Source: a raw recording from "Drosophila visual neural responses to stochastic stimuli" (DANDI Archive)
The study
The authors image neurons of the motion-detection circuit in the optic lobe of living fruit flies by two-photon microscopy while the flies view visual stimuli. They alter ion channel expression in single cell types to ask how the timing of excitatory and inhibitory inputs relates to the speed tuning of the direction-selective T4 (light edges) and T5 (dark edges) cells.

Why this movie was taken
It is one of many recordings collected to compare T4/T5 responses between manipulated and control flies. By its label this female is a genetic control: a slo overexpression transgene with no target cell type. T4 and T5 express GCaMP6f (brighter when calcium rises; 930 nm excitation). Left panel: fluorescence, fixed contrast. Right panel: dF/F against each pixel's 25th percentile in this clip, from -33.7% (black) to +247.5% (white). The clip is the first 780 of 12762 raw frames, 4 averaged per frame: 195 frames about 0.31 s apart, 0 to 59.69 s (assuming 13 Hz; the series header says 3 Hz). The session included random gratings, but stimulus type and times in this clip are not stored. Frames appear already motion-corrected (possible black margins, jumps); 1 px smoothing; bleaching uncorrected. Stripes or uniform flicker are probably stray stimulus light. Scale and orientation unknown. The clip was not chosen for its content and may be uneventful.

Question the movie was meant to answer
Does calcium in the labelled T4/T5 neurons of this control fly change during the recording, and if so where, when and for how long?

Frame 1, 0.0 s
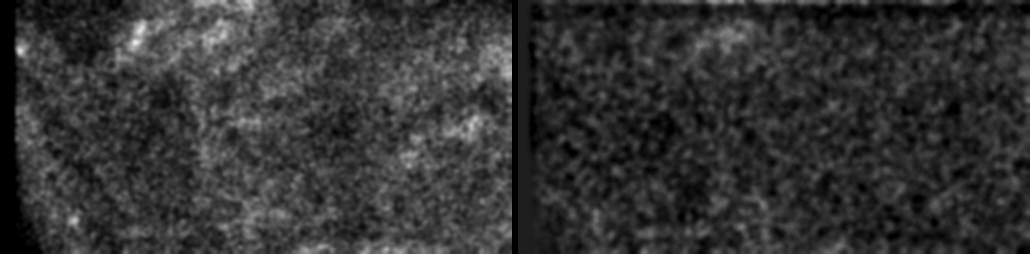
T4 and T5 neurons are the first cells in the fly's motion pathway to respond selectively to direction. From other work, T4 dendrites in the medulla compare light-edge signals from neighbouring points in visual space, while T5 dendrites do the same for dark edges in the lobula. Each cell combines excitation and inhibition arriving at different times, so its preferred direction depolarizes it best and opens voltage-gated calcium channels. The axons carry that signal to the lobula plate, where four layers represent four directions of motion. The wider study shifts input timing by changing channels such as slo, a calcium-activated potassium channel that speeds repolarization. In this control the slo transgene has no target cell, so the circuit should run with its native channels.

At the start, most labelled neurites sit near their resting calcium. GCaMP6f outlines a dim, grainy neuropil with brighter patches along one margin and in a band on the far side, but dF/F is low and speckled almost everywhere, including the close-up, as expected from photon noise. Only one bright marginal patch is modestly above its own baseline, possibly a few terminals that are already active. The patches probably hold denser or more calcium-loaded processes, but one frame cannot identify their layer.

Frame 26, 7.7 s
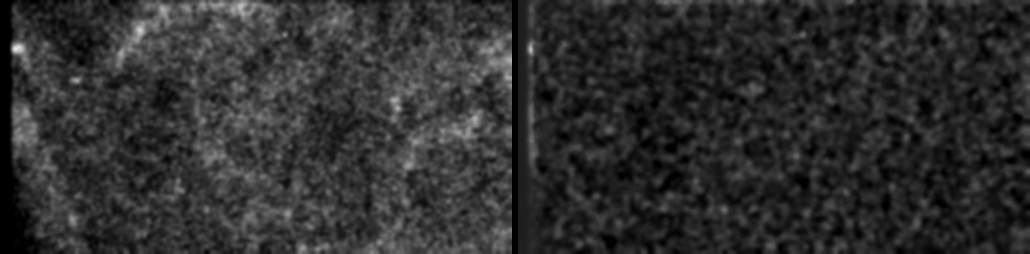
The T4 and T5 neurons stay near resting calcium through most of these first eight seconds. The patch raised along the margin at the start is back at baseline by 1.2 s and does not return. GCaMP6f can decay that fast once calcium channels close and pumps clear the ion, so a brief burst in a few processes is possible. However, the dark border beside the patch at 0.0 s suggests the tissue was displaced in that frame, which weakens my earlier reading of active terminals. At 0.3–0.6 s the whole field also brightens diffusely and then settles; the other flies of the dataset show the same start-up change, so it probably belongs to the stimulus or the start of scanning, with no local group standing out.

After that dF/F stays speckled, and the small bright spot in the neuropil at 7.7 s is no larger than the flicker. The slow dimming toward 7.4 s is nearly equal in bright and dim tissue, as expected if stray stimulus light fell while calcium stayed the same.

In other recordings, T4 and T5 answer motion in their preferred direction most strongly, though they also respond to local flashes (PMC5582866). Here they were probably undriven or too weakly driven to detect.

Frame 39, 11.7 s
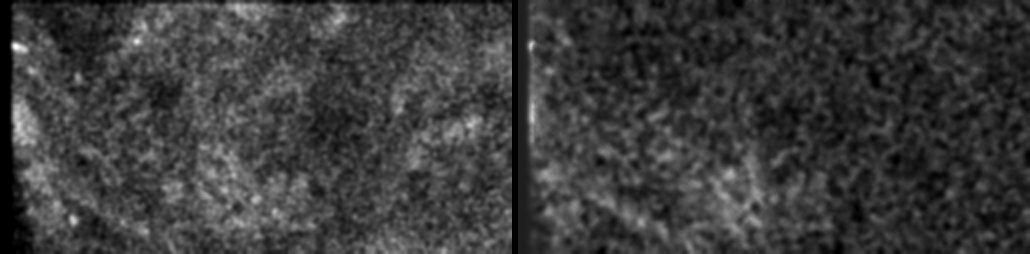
The T4/T5 population now shows its first convincing regional calcium rise, and it moves. At 11.1 s a diffuse group of processes on the near-margin side rises above baseline; at 11.4 s a chain of puncta just inward of it leads; by 11.7 s that has faded, while a diagonal strip and a broader patch farther along brighten in both GCaMP6f fluorescence and dF/F. The far band stays at baseline, so the tissue did not brighten as a whole.

Neighbouring columns in these neuropils view neighbouring points in space (PMC5582866). A moving edge could therefore depolarize successive groups of T4/T5 cells, opening calcium channels in one as the previous group's calcium is cleared. That is my interpretation: stimulus timing is not stored.

Before this, the background steps up evenly at about 8 s, as stray light would if the screen brightened. Processes in the middle neuropil rise faintly beyond that step at 8.6 s, probably a weak answer to the light. A thin, kinked neurite near the margin stands out from 8.9 s and is sharp again at 11.4 s. Brief activity in that process or drift into the focal plane could each explain it, since the image also shifted.

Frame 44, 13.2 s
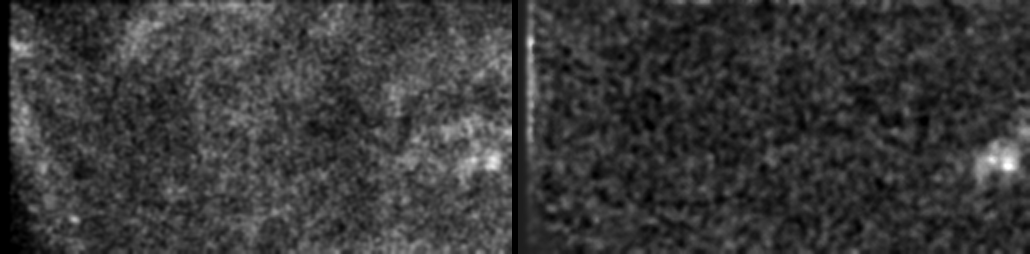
The T4/T5 processes now fire in sequence across the neuropil, which strengthens my guess of successive activation. The broad patch and diagonal strip fade as a compact group farther along rises strongly at 12.0 s. That group weakens by 12.3 s, with its activity extending toward the far band, and is nearly at baseline by 12.6 s. Part of the far band then brightens at 12.9 s, and the peak lies nearer its outer end at 13.2 s. A weaker patch in the near-margin corner also rises at 12.0 s, off this path.

Each group is bright for only about 0.3–0.6 s, consistent with brief depolarization, calcium-channel opening and rapid clearance. An edge crossing the visual field would drive retinotopically neighbouring cells this way. Four other control flies, recorded separately, also show an ordered advance in these same seconds, so a shared visual stimulus is a much better explanation than spontaneous activity, although its kind is not stored.

Only a faint signal bridges the groups at 12.6 s, perhaps because fewer active processes lie in this plane. Slight tissue movement may alter the outlines, but it does not easily explain an ordered advance.

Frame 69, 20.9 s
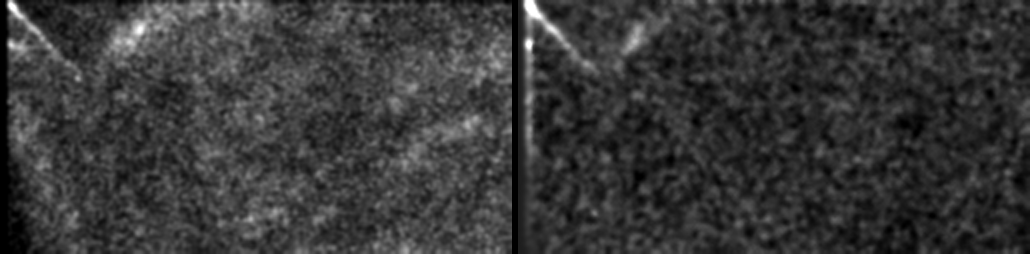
The T4/T5 processes clear their calcium and fall quiet, then a new rise begins at the opposite end of the neuropil. The far-band group that peaked at 13.2 s is at baseline by 14.5 s and stays there, so no sustained calcium outlasts the sequence. From 14.5 to 19.7 s dF/F shows only speckle, although GCaMP6f still outlines the same bands. The cells were probably undriven, or facing motion they do not prefer.

At 20.3 s a thin, straight neurite at the margin brightens abruptly along its visible length, after only a trace at 20.0 s, and it is still bright at 20.9 s. A patch of neighbouring neuropil, lying where the neurite points, rises more weakly at 20.9 s. One possibility is that depolarization opened calcium channels in an axon or connecting fibre and nearby processes. This is a different process from the kinked neurite that preceded the first sequence, so one cannot be used to interpret the other. A step in focus remains possible, because a neurite just outside the plane would appear equally suddenly. No sweep has followed so far.

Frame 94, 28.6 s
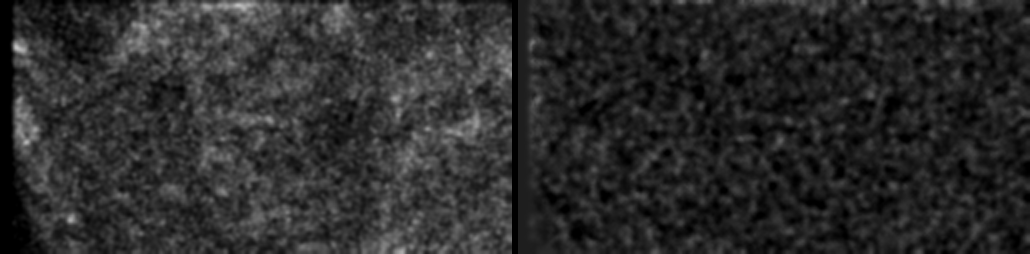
The T4/T5 processes fire in a second sequence from the near margin to the far band, about 12 s after the first began. A patch at the near margin rises at 23.1 s and fires strongly at 23.4 s, with several bright puncta that may be swollen sites along axons or dendrites where calcium entry is concentrated. At 23.7 s activity has moved inward and a second group joins it. That side leads by 24.0 s, and a group farther along follows at 24.3 s. Little is raised at 24.6 s, perhaps because few active processes there lie in this plane. The far band then fires at 25.2–25.5 s, to about three times its baseline, and has mostly cleared by 25.8 s.

Each site is bright for 0.3–0.6 s, as expected if an edge excites neighbouring cells in turn. The sequence starts in a different near-margin patch from the first but reaches almost the same far-band site, so some processes may answer both. Other control flies also show an ordered advance in these seconds, which supports a shared stimulus.

The straight marginal neurite fades while the patch beside it peaks, so the two do not simply share one calcium signal. After 26 s the background falls evenly, as stray light would, and by 28.6 s the population is quiet.

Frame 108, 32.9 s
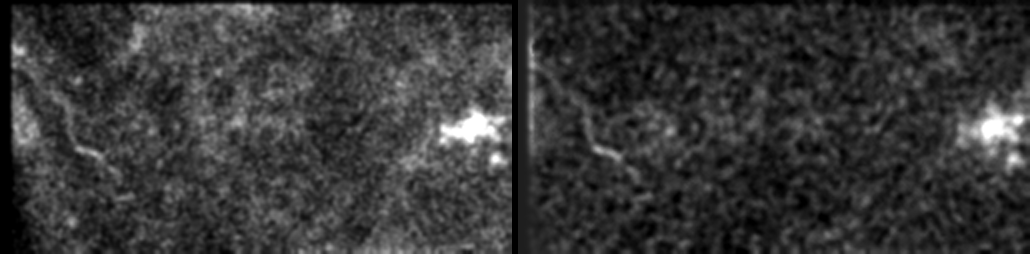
A compact group of T4/T5 processes in the far band fires strongly at 32.9 s, after about three seconds of quiet. GCaMP6f there rises from baseline to more than triple it within about 0.6 s, with a smaller bright spot just beside the core. Such a fast, local rise suggests strong depolarization and calcium-channel opening in a few neighbouring cells, probably driven by an edge moving in their preferred direction. The group reaches the limit of the view, so it may extend further.

From 32.0 to 32.6 s processes in the middle of the neuropil rise faintly. The background steps up evenly at the same moment, as it did at 8 s, when the same part of the neuropil also rose. Stray light alone would lift all tissue equally, so a weak response to the screen brightening is more likely than a repeat of the near-to-far sequence.

The kinked neurite near the margin also reappears at 32.9 s, about a second after that step, as it did after 8 s. Its repeated timing makes activity a fair reading, but drift into focus remains possible. Drift alone cannot readily explain the far-band burst, because most neuropil stays near baseline.

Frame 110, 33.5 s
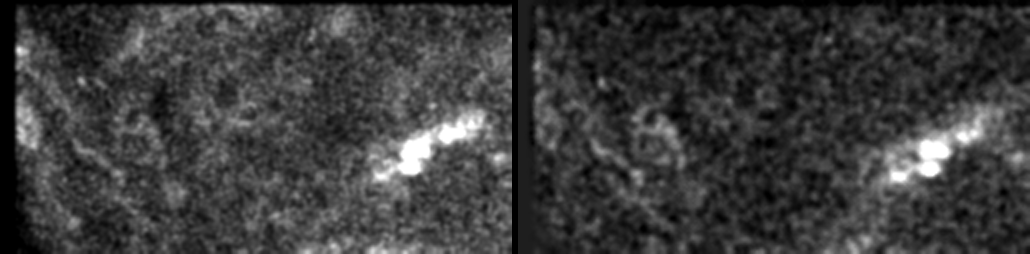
The T4/T5 processes now fire one after another along the far band, from its outer end inward. At 32.9 s the outer group is brightest. By 33.2 s the GCaMP6f signal has extended inward as two linked clusters, and by 33.5 s the strongest puncta lie farther in while the outer end fades. Calcium thus rises ahead and clears behind within about 0.3–0.6 s. Tissue drift cannot easily explain this, because the near-margin neurite barely moves.

The advance runs opposite to the outward ones at 11.1–13.2 and 23.1–25.5 s. One guess is an edge moving the other way, exciting T4/T5 cells with the opposite preferred direction. These frames cannot show whether the same processes fired each time.

The saturated puncta are probably boutons or dendritic segments with dense calcium entry. On the near-margin side a faint ring appears by 33.5 s, perhaps a looping neurite or a cluster of terminals, through weak activity or a focus change. The marginal neurite keeps about the same overall contrast, so it gives no sign of a focus shift between these frames.

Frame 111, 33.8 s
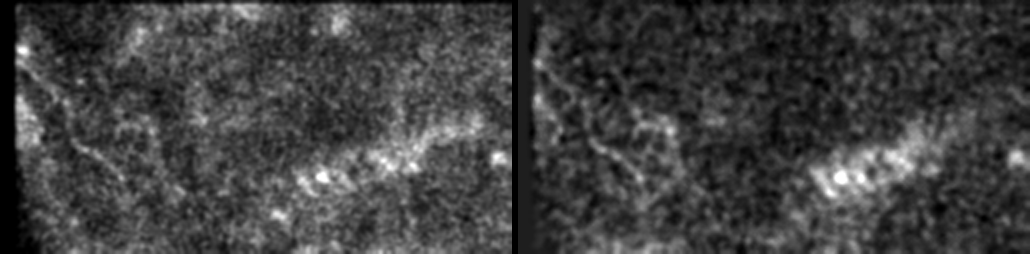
The wave of T4/T5 activity advances farther inward along the far band but is now weaker. The puncta that saturated at 33.5 s fall to a moderate dF/F within one frame, while two compact puncta and a short oblique process light up ahead of them. Behind this front, the band keeps a diffuse glow that fades toward its outer end. Calcium entry has probably stopped there, leaving the pumps and the slower unbinding of calcium from GCaMP6f to set the decay. The weaker peak may mean fewer driven cells, weaker depolarization or fewer active processes in this plane.

The continued step to new processes supports neighbouring cells being recruited in turn, as a moving edge would do. A separate spot at the band's outer limit brightens out of sequence, so it may belong to a cell with a different receptive field or preferred direction.

The marginal neurite and the ring beside it stay raised in the same places and change little from 33.5 s. A lasting weak calcium rise there or a steady focus offset would both look like this.

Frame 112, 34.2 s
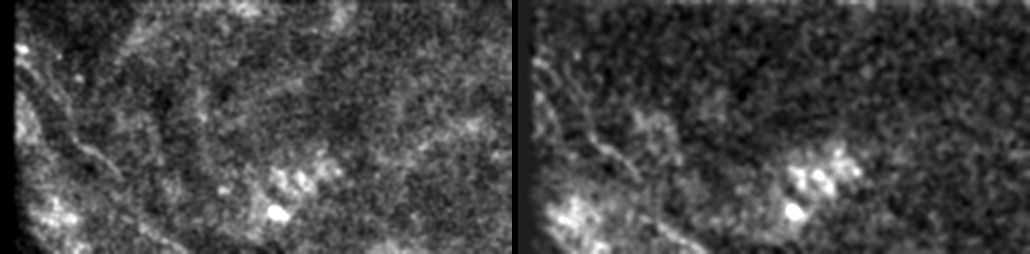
The T4/T5 wave moves another step inward and regains strength, so its weakening at 33.8 s was not the start of its end. Processes just beyond the previous front now rise strongly in dF/F, including a cluster of puncta and one large, saturated site farther in. That site was already about 80% above its baseline at 33.8 s, so its depolarization built up over two frames as the front arrived. It is also among the brighter spots nearby at rest, as expected of a bouton or process rich in indicator. Behind it, the two earlier puncta and the band's diffuse glow fall to near baseline within one frame, as expected if calcium entry stopped there and the ion was quickly cleared. The spot at the outer limit fades too.

A patch in the near-margin corner also fires, well away from this front, and its GCaMP6f signal more than doubles within one frame. It may hold cells driven by another part of the stimulus, or another layer. A thin process appears beside it, perhaps active too, or brought into the plane by a small focus change.

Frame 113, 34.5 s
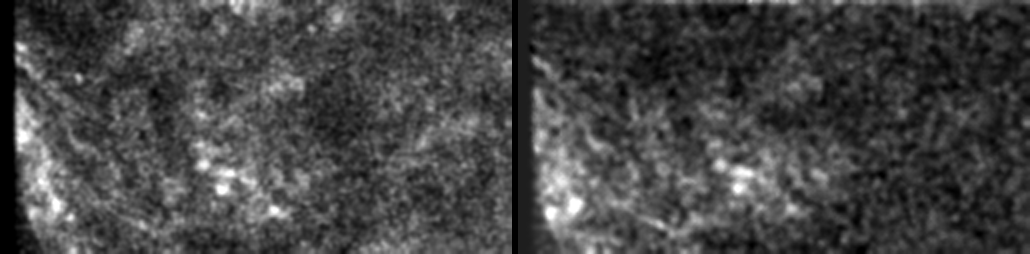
The T4/T5 wave moves another step toward the near margin. Two or three puncta just beyond the old front now rise in both GCaMP6f fluorescence and dF/F; one was already faintly visible at 34.2 s, so at least that site was there before it lit up. Behind them, the cluster fades and the large saturated site drops to about half within one frame. Calcium entry there has probably ended, with clearance and GCaMP6f unbinding setting the fall.

A weaker, grainy rise now spreads through the near-margin half, while the outer part of the far band is at baseline. This could be many cells driven together by a broad edge or several stimulus features. The corner patch near the margin reaches its peak in this frame, at more than three times baseline, with separate bright puncta in raw fluorescence, while the image position holds steady. That marks it as a second driven group rather than displaced tissue. Because it peaks together with the middle front but lies far from it, the two may be different layers or neuropils that view the same edge.

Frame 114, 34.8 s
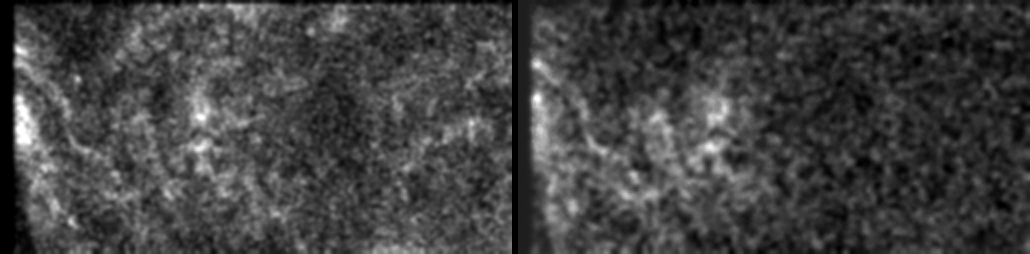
The T4/T5 wave steps again toward the near margin, about two seconds after it began in the far band, but with a lower peak. The two brightest puncta of 34.5 s fall close to baseline, and the diffuse glow behind them clears. Calcium entry there has probably ended, as it did behind each earlier front. Two clusters just ahead, and to one side, now lead in both GCaMP6f fluorescence and dF/F, with a weaker strip of processes still nearer the margin. This fits a moving edge recruiting the next neighbouring cells; the lower peak could mean fewer driven cells or fewer active processes in this plane.

The marginal neurite gains contrast as activity reaches this side and keeps its position, so sideways drift does not explain the puncta's step. It may be an active process itself, although a focus change cannot be excluded. The diffuse near-margin rise partly persists. The corner patch falls to about half its peak within one frame, the same fast decay as the other driven groups, so its rise was brief activity.

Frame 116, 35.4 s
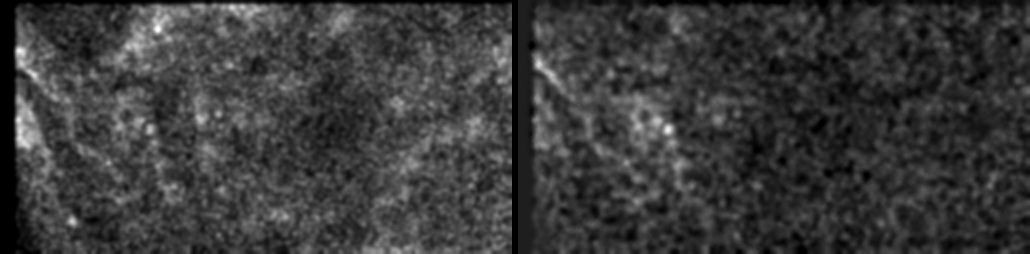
The T4/T5 wave takes one more step toward the near margin and then begins to die down. The strip of processes that was only weakly raised at 34.8 s becomes the brightest group at 35.1 s, as expected if neighbouring cells are depolarized in turn, while the two clusters that led before it drop to a faint glow. The strip overlaps the faint ring first seen at 33.5 s, so these processes were weakly raised well before the front arrived. By 35.4 s about three quarters of the strip's rise remains, and no group nearer the margin takes over.

One compact punctum in the strip stays bright at the same place in both frames. It may be a bouton or dendritic site where calcium entry lasts longer or clearance is slower.

The sweep has lasted about 2.5 s, close to the two outward sequences at 11.1–13.2 and 23.1–25.5 s. Edges moving at similar speeds in opposite directions could explain all three, and other control flies also show an ordered, reversed advance in these seconds. The wave may stop because the edge has left these receptive fields or because the remaining responding processes lie outside this plane. The marginal neurite is most distinct while the strip peaks, which fits shared activity as well as a focus change.

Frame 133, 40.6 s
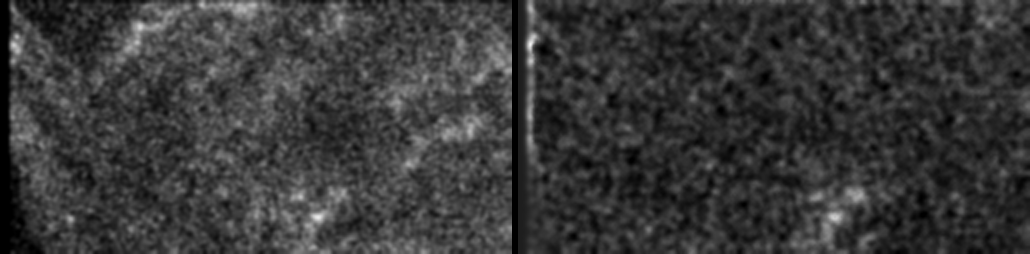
The T4/T5 processes return to rest after the sweep, stay quiet for about three seconds, and then a new compact group fires. The last strip is only modestly raised by 36.3 s and reaches baseline at about 37 s, so its calcium fell over roughly 1.5 s, more slowly than in the far-band groups. Longer calcium entry or slower clearance in those terminals could explain this. From about 37 to 39.7 s dF/F is only speckle, while GCaMP6f still outlines the far band: these are labelled processes at resting calcium, probably undriven or facing motion they do not prefer.

From 40.3 s several puncta and short processes between the near margin and the far band rise, and by 40.6 s they stand out clearly in both fluorescence and dF/F, having been at baseline at 39.7 s. Calcium channels probably opened in a few neighbouring cells as a stimulus reached their receptive fields. The site is close to the group that fired at 12.0 and 24.3 s. It lies near the limit of the view, so it may extend further. The bright line along the near margin follows the displaced tissue edge, so it is not evidence of calcium.

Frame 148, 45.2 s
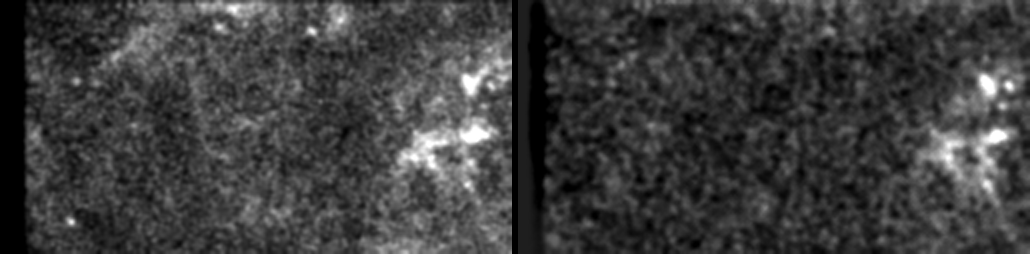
Two separate T4/T5 groups fire in place, the population rests, and then the far band fires strongly again. The group that fired at 40.6 s is still strong at 41.2 s and fades only after 41.5 s. A second group, with a small ring of puncta beside the outer part of the far band, rises from 40.9 s, peaks at 41.8 s and fades by about 42.5 s. Each stays above half its peak for 1.2–1.5 s, two or more times as long as most swept groups, and nothing lights up between them. This is therefore not a repeat of the outward sequence. A few cells may have been driven longer by a local or slow feature, or have fired spontaneously.

Processes return to baseline by 43.1 s and remain there at 44.3 s. After a trace at 44.9 s, a branched network and several saturated puncta have risen by 45.2 s in both fluorescence and dF/F, so calcium channels probably opened across several neighbouring cells within about 0.6 s. The group resembles the one that began the inward sweep, but no advance is visible yet. Other spots sharpen with little dF/F as the tissue shifts, so focus may contribute there, but it hardly explains the far-band burst.

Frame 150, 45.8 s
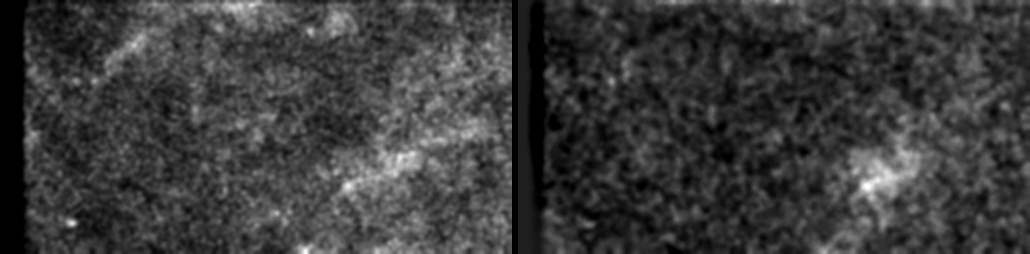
The T4/T5 processes begin a second inward sweep, confirming that the far-band burst at 45.2 s was its first step. By 45.5 s the saturated outer puncta have fallen by about half, while a diagonal strip farther in rises strongly, with a small punctum ahead of it. By 45.8 s the strongest dF/F is around that leading punctum, and the outer band is close to baseline. A fainter rise at the limit of the view may extend the front.

This repeats the order of the sweep that began at 32.9 s, so a second edge moving the same way through these receptive fields is a likely cause. Each group again clears within about 0.3–0.6 s, but the peak is weaker and broader, perhaps because fewer strongly driven processes lie in this plane.

GCaMP6f still outlines the outer band at 45.8 s despite low dF/F, as expected of indicator-rich processes at resting calcium. The near-margin half stays quiet. The image is displaced sideways by more than at any earlier time in the clip, yet no marginal neurite stands out in dF/F, so displacement alone does not create that signal.

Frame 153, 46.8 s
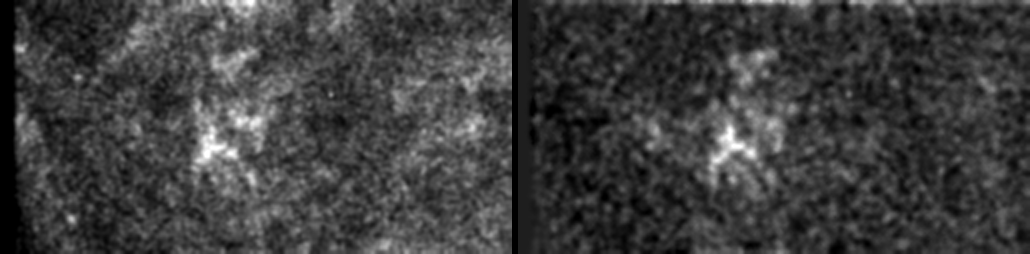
The second inward T4/T5 sweep crosses the middle of the neuropil and regains strength in a compact, branched process. At 46.2 s two puncta just inward of the old front lead. By 46.5 s they have cleared, and only a weak, broad rise marks the front. By 46.8 s a forked process there is saturated in dF/F, with weaker patches around it, while the far band is at baseline. Its site was already faintly raised at 46.5 s, so depolarization probably built up over about 0.3–0.6 s.

The fork may be part of one cell's dendrite or axon terminal, with calcium channels opening along several branches, though overlapping neighbours could look the same. The dip and recovery suggest that peak height depends partly on which active processes lie in this plane, so a weaker front need not mean a weaker stimulus.

The tissue shifts slightly, brightening its edge, but that hardly explains the ordered advance. About 1.6 s in, the pace resembles the first inward sweep, consistent with a similar moving edge.

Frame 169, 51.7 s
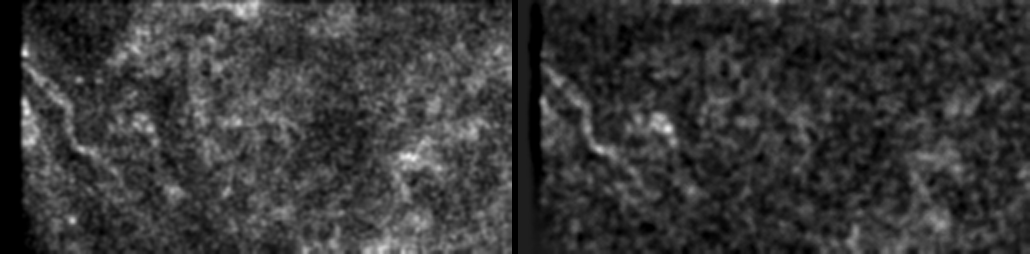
The T4/T5 processes finish the second inward sweep near the margin, rest, and then show a weaker, diffuse rise that is hard to separate from tissue movement. At 47.1 s the forked process has halved while two compact groups beyond it fire, one reaching about three times baseline. At 47.4 s activity moves into the near-margin patch where the outward sequence began at 23.1 s, and by 47.7 s only small spots remain there. The sweep thus crossed the view in about 2.5 s, much like the first. At 48.3 and 49.2 s most of the neuropil is flat in dF/F, so the cells are probably undriven.

From 49.8 s near-side patches, the middle neuropil and part of the far band rise modestly and nearly together. The near-side patch peaks at 50.2 s and the middle at 50.5 s, while the far-band part stays raised to 51.7 s. These changes take one to three seconds and overlap, so they do not form an outward sequence like those at 11.1 and 23.1 s.

The image shifts sideways as this begins, and the marginal neurite and the puncta beside it sharpen steadily over the same frames. The other control flies show no matching sweep then. Movement of this fly's brain is therefore a likely contributor, with some activity possible.

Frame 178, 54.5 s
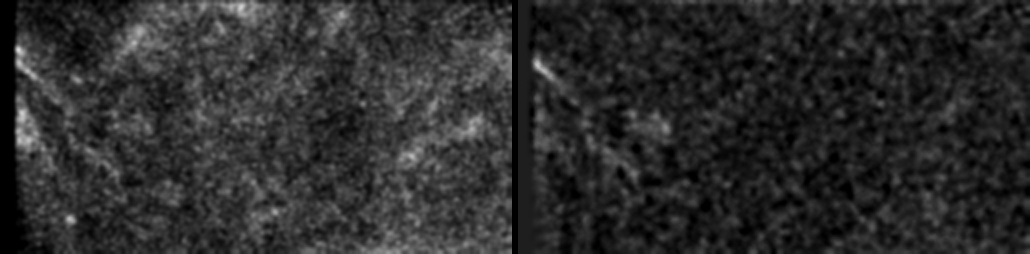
The T4/T5 population settles back to rest without a third inward sweep. In the far band a thin, branched process sharpens at 52.3 s in both GCaMP6f fluorescence and dF/F, but it stays in place, dims through 52.9 s and never becomes a burst. Two small patches in the middle neuropil also rise briefly at 52.3 s. Nothing advances, so these are weak local activity or processes carried into the focal plane.

The cluster of puncta beside the marginal neurite stays raised until about 53.5 s and is faint by 54.5 s. That is over two seconds, whereas most groups in the sweeps cleared in 0.3–0.6 s. Sustained calcium entry in a few terminals could explain it, but the neighbouring neurite gains and loses contrast over the same period while the image is displaced, so a slow drift in focus is at least as likely.

From about 53 s the background also falls evenly across bright and dim tissue, as stray stimulus light would if the screen darkened. By 54.5 s the far band is still outlined by GCaMP6f but is at baseline dF/F, so these cells are probably undriven.

